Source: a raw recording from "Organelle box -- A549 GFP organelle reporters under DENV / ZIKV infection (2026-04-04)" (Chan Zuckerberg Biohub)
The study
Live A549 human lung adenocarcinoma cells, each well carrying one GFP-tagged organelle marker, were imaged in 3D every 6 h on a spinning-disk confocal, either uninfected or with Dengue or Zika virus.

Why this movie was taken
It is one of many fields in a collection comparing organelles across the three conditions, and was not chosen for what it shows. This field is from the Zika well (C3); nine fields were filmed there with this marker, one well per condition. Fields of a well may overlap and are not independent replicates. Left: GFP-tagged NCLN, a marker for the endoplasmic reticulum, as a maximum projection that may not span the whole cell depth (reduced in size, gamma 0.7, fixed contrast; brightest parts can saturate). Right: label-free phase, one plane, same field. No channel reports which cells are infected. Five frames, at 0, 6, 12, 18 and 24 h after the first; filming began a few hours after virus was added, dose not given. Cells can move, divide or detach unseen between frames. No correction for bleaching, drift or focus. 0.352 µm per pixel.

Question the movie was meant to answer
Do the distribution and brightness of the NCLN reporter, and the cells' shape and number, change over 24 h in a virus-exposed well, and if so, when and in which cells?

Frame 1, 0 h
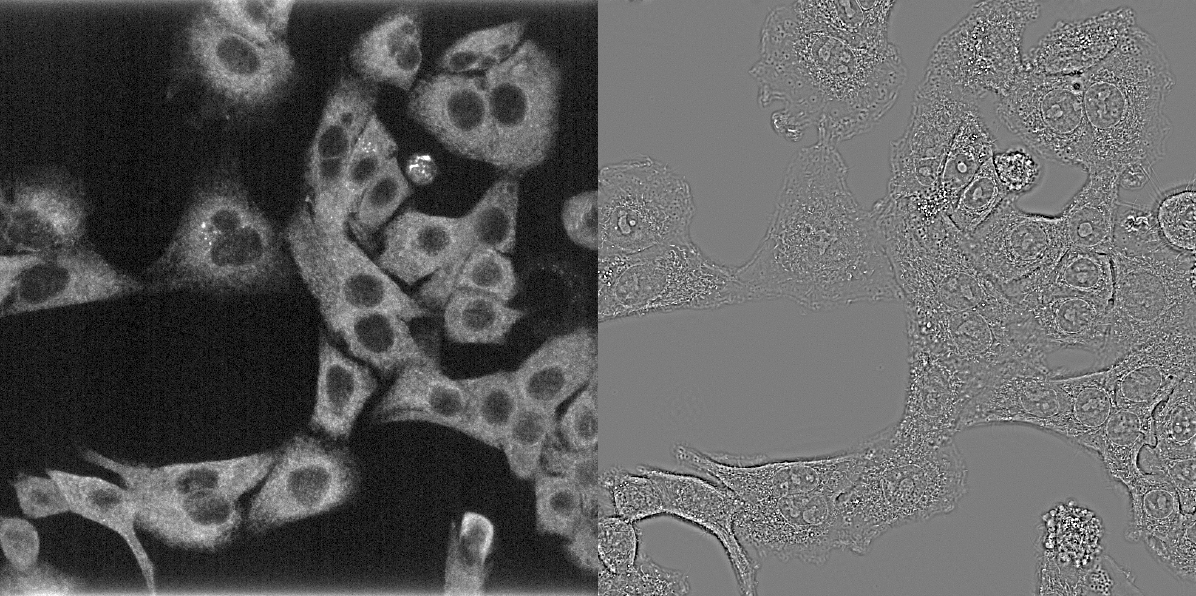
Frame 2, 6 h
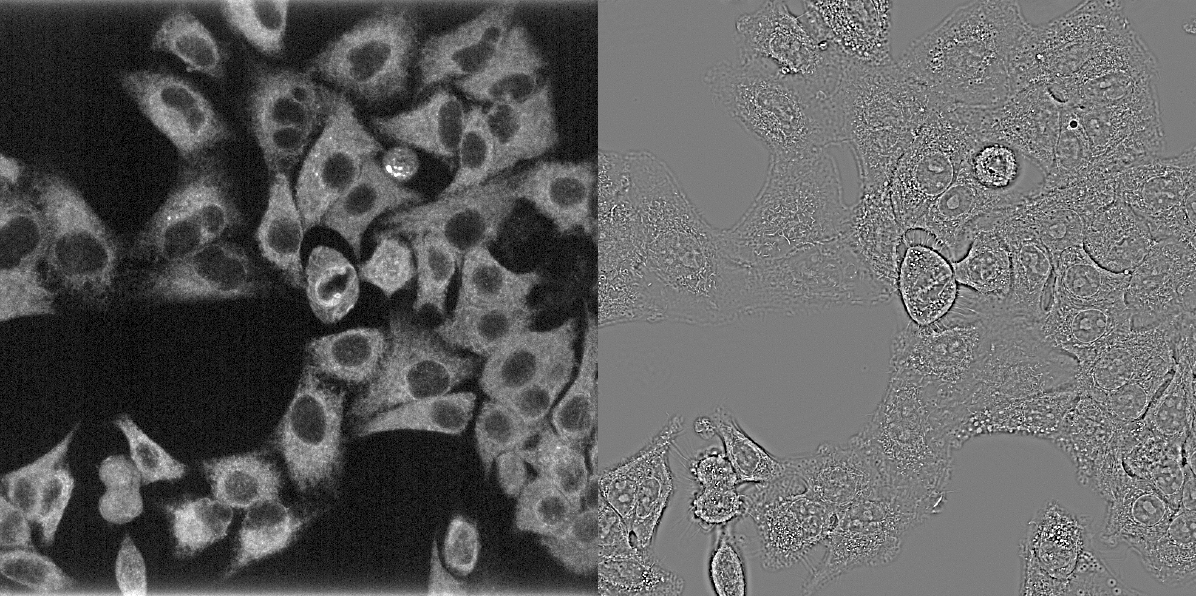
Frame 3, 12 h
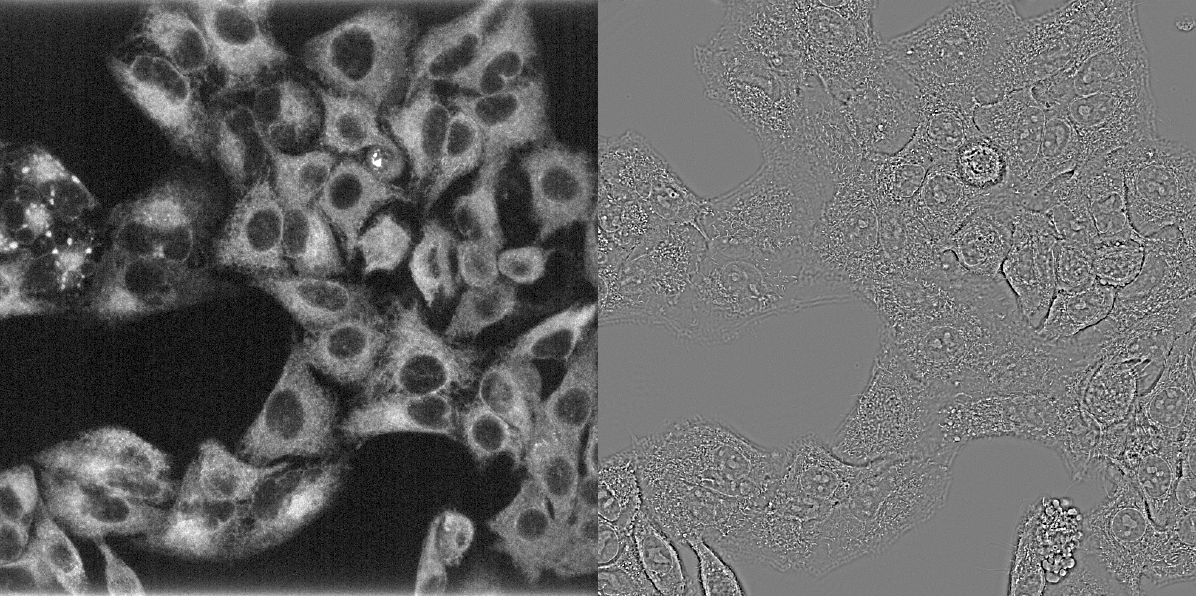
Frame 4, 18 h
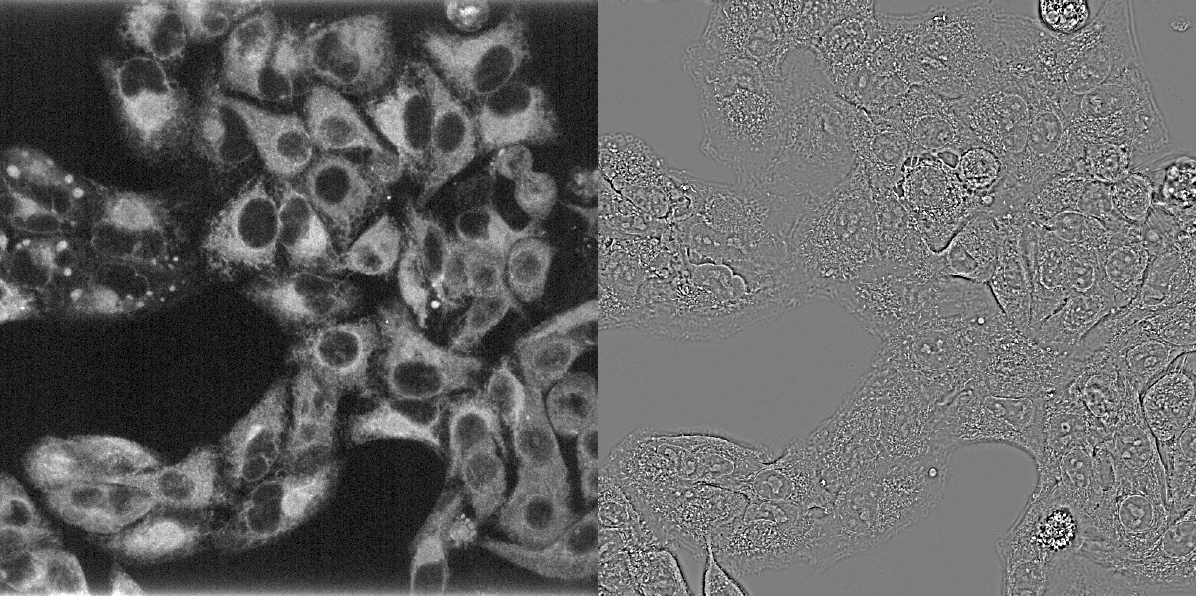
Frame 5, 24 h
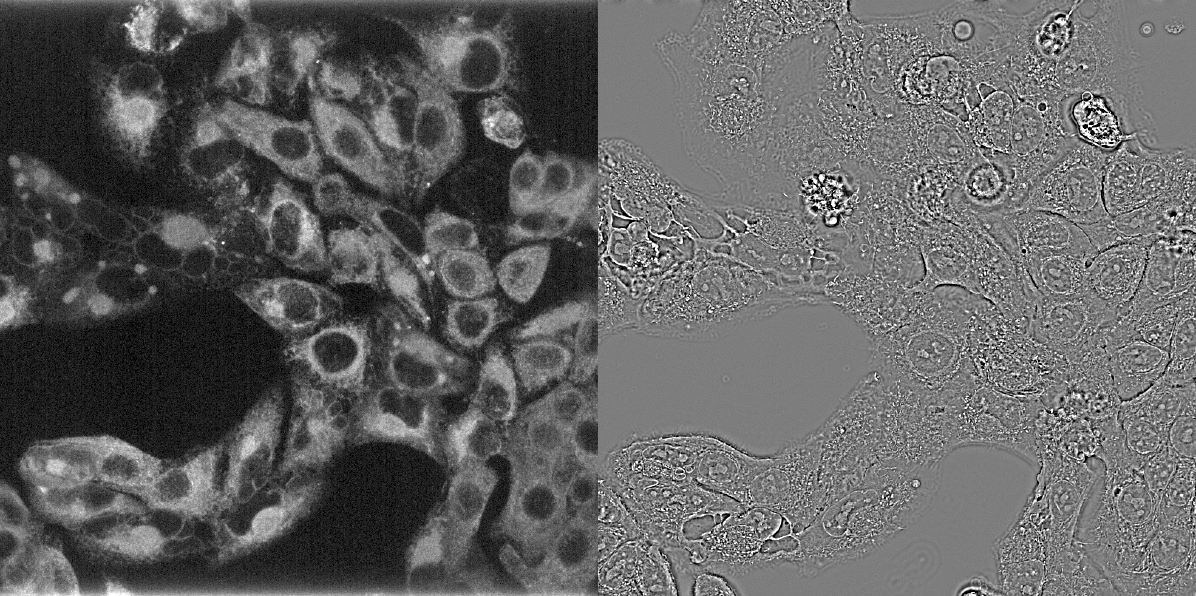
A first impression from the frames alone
Juxtanuclear ER masses compact into smooth bodies, some lying in a hollow of the nucleus. Seen: diffuse one-sided patches at 12 h become sharper and rounder by 18-24 h without clear brightening, and several nuclei are dented or crescent-shaped beside them. Known (notes): Zika replication membranes gather on one side of the nucleus in A549 cells. Inference: compaction without brightening suggests gathering of existing ER rather than new reporter synthesis, and the fitted nuclear shape suggests a body or surrounding cage stiff enough to deform the nucleus. The presence of nicalin in the mass would mean translocon-associated membrane is recruited there, unless the tag itself drives membrane stacking.

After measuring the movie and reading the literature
Cell membranes gather beside the nucleus, Zika well
In a Zika-exposed well of lung cells, the internal membrane network (the ER) drew together into a dense one-sided body beside the nucleus in the cells followed, as earlier studies describe, but a link to dented nuclei was not shown here.

Two parts of the finding fail or stay open. Nuclear denting beside masses was not shown to exceed controls: only 5 of 11 outlines succeeded, with the same median dent (0.70 um) as 16 uninfected nuclei, and bean-shaped nuclei occur without virus. The test missed a dent visible by eye, so it is weak evidence either way. And compaction in the sense of shrinking occurred in only 1 of 4 masses.

What is seen is narrower. Several cells carry a diffuse one-sided ER patch at 12 h that has a sharper border by 18-24 h. In 4 of 4 masses measured the edge was sharper at 24 than at 12 h, though 2 of 4 softened after 18 h; contrast with the surround rose in 3 of 4; none brightened and all dimmed, as did the field. Rounding was clear in 1 of 4. Two chosen nuclei are hollowed by about 2.5 and 3.0 um in hand outlines, the second drawn on the label-free panel.

Could the projection or focus have made this? A projection merges depths, so thick cytoplasm can mimic a mass, and candidates in uninfected fields overlap in edge and contrast. Fine texture also rises in the exposed fields, so focus may add to the sharpening. Neither easily explains the number: candidates rise to 9.9 and 7.0 per 10^4 um2 in two Zika fields and 7.7 in one Dengue field, against 1.6-3.4 in three uninfected fields. By eye, unblinded, sharp bodies were seen in 3 of 3 exposed fields and 0 of 3 uninfected ones. Each condition is one well.

The best explanation, inferred and not tested, is the flavivirus replication compartment. No viral marker or 3D stack is available. PMC8699624 already describes ER compaction at 12 h, a juxtanuclear body by 24 h and a bean-shaped nucleus beside it, with DENV-2 similar but slower. PMC10754076 filmed the gathering live and gives 50-300 um2, which contains the 65-204 um2 here. PMC13288479 shows one-sided clusters in vimentin cages in Zika-infected A549.

The inferences about stiffness and about existing ER rather than new synthesis are unsupported: nothing here measures force, and bleaching hides synthesis. What remains new is only that a nicalin reporter marks the body in live A549. Two searches found no earlier report, but an ER protein may simply be carried along. A second ER marker, viral staining and 3D nuclear outlines would decide it.

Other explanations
1. Aggresome/ER-stress response distinct from the replication compartment: about 6%. For: PMC13288479 calls the clusters aggresomes. Against: it finds viral RNA, viral proteins and calnexin in them, so the two largely coincide.
2. Tag-driven membrane stacking: about 3% as sole cause. Against: same line, no sharp bodies by eye in 3 of 3 uninfected fields. A tag effect only in infected cells is not excluded.
3. Thick cytoplasm, rounding or crowding in the projection: about 4%. For: the detector marks such cells in uninfected fields, and its edge and contrast values overlap. Against: uninfected_1 is more crowded (cell cover 0.81 vs 0.53) without such bodies; one body is also seen in phase as a granular zone fitted to a concave nucleus.
4. Focus or image sharpness change: about 1% as sole cause. For: fine GFP texture rises in all 3 exposed fields (0.118 to 0.153; 0.117 to 0.159; 0.120 to 0.159) and little or not in uninfected (0.114 to 0.130; 0.123 to 0.123; 0.131 to 0.123), so a well-wide focus difference could add to the sharper edges; ER remodelling would give the same rise. Against: defocus does not empty cytoplasm on one side of a nucleus.
5. Dying cells: about 1% for the measured cells, which remain spread with visible nuclei.
For the nuclear dents alone, ordinary A549 nuclear irregularity is a live rival and not excluded.

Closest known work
Nearest, PMC8699624 (opened, passages): after Zika infection the ER compacts at 12 h and becomes one juxtanuclear viroplasm by 24 h, nucleus typically concave and bean-like beside it; DENV-2 similar, slower. Same: timing scale, one-sided mass, both viruses, dent as seen in 2 nuclei here. Differs: SNB19 cells, stained, toroidal shape, calnexin.
PMC10754076 (opened, passages): live Zika ER clusters growing, merging and converging beside the nucleus, 50-300 um2, with dsRNA and NS proteins. Differs: RR-mNeonGreen marker; no nuclear dent in passages read.
PMC13288479 (opened, passages): one-sided clusters with vimentin cage in Zika- and West Nile-infected A549; calnexin shown for West Nile. Same cell line; fixed.
PMC13517270 (opened, passages): NS3 alone makes an ER-recruiting body; thapsigargin did not overtly change ER morphology.
PMC9640912 (opened, passages): live ER reporter in DENV infection; perinuclear ER signal rises, unlike the dimming masses here.
PMC7708840 (abstract): dense central tubular ER in Zika infection.
PMC7505659 (abstract): nicalin in a multipass translocon.
Left as new: only nicalin as the marker, live, in A549.

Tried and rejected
Automatic nuclear solidity in all fields: rejected, outlined gaps between cells. Seeded nuclear outlines: 6 of 11 mass-adjacent and 1 of 17 uninfected failed; no difference (p=0.65), and it cannot count as a true negative because it missed the dent visible in the upper-left nucleus at 18 h. First candidate detector: phase filter removed visible positives, counts discarded; rescaled version used only as a trend because it has false hits. Edge and contrast as a single-cell classifier: failed, values overlap controls. Seed at 12 h for the cell left of the pair failed. Search by nuclear indentation wording gave nothing relevant. My earlier statement that neighbours stayed unchanged was not measured and is withdrawn.

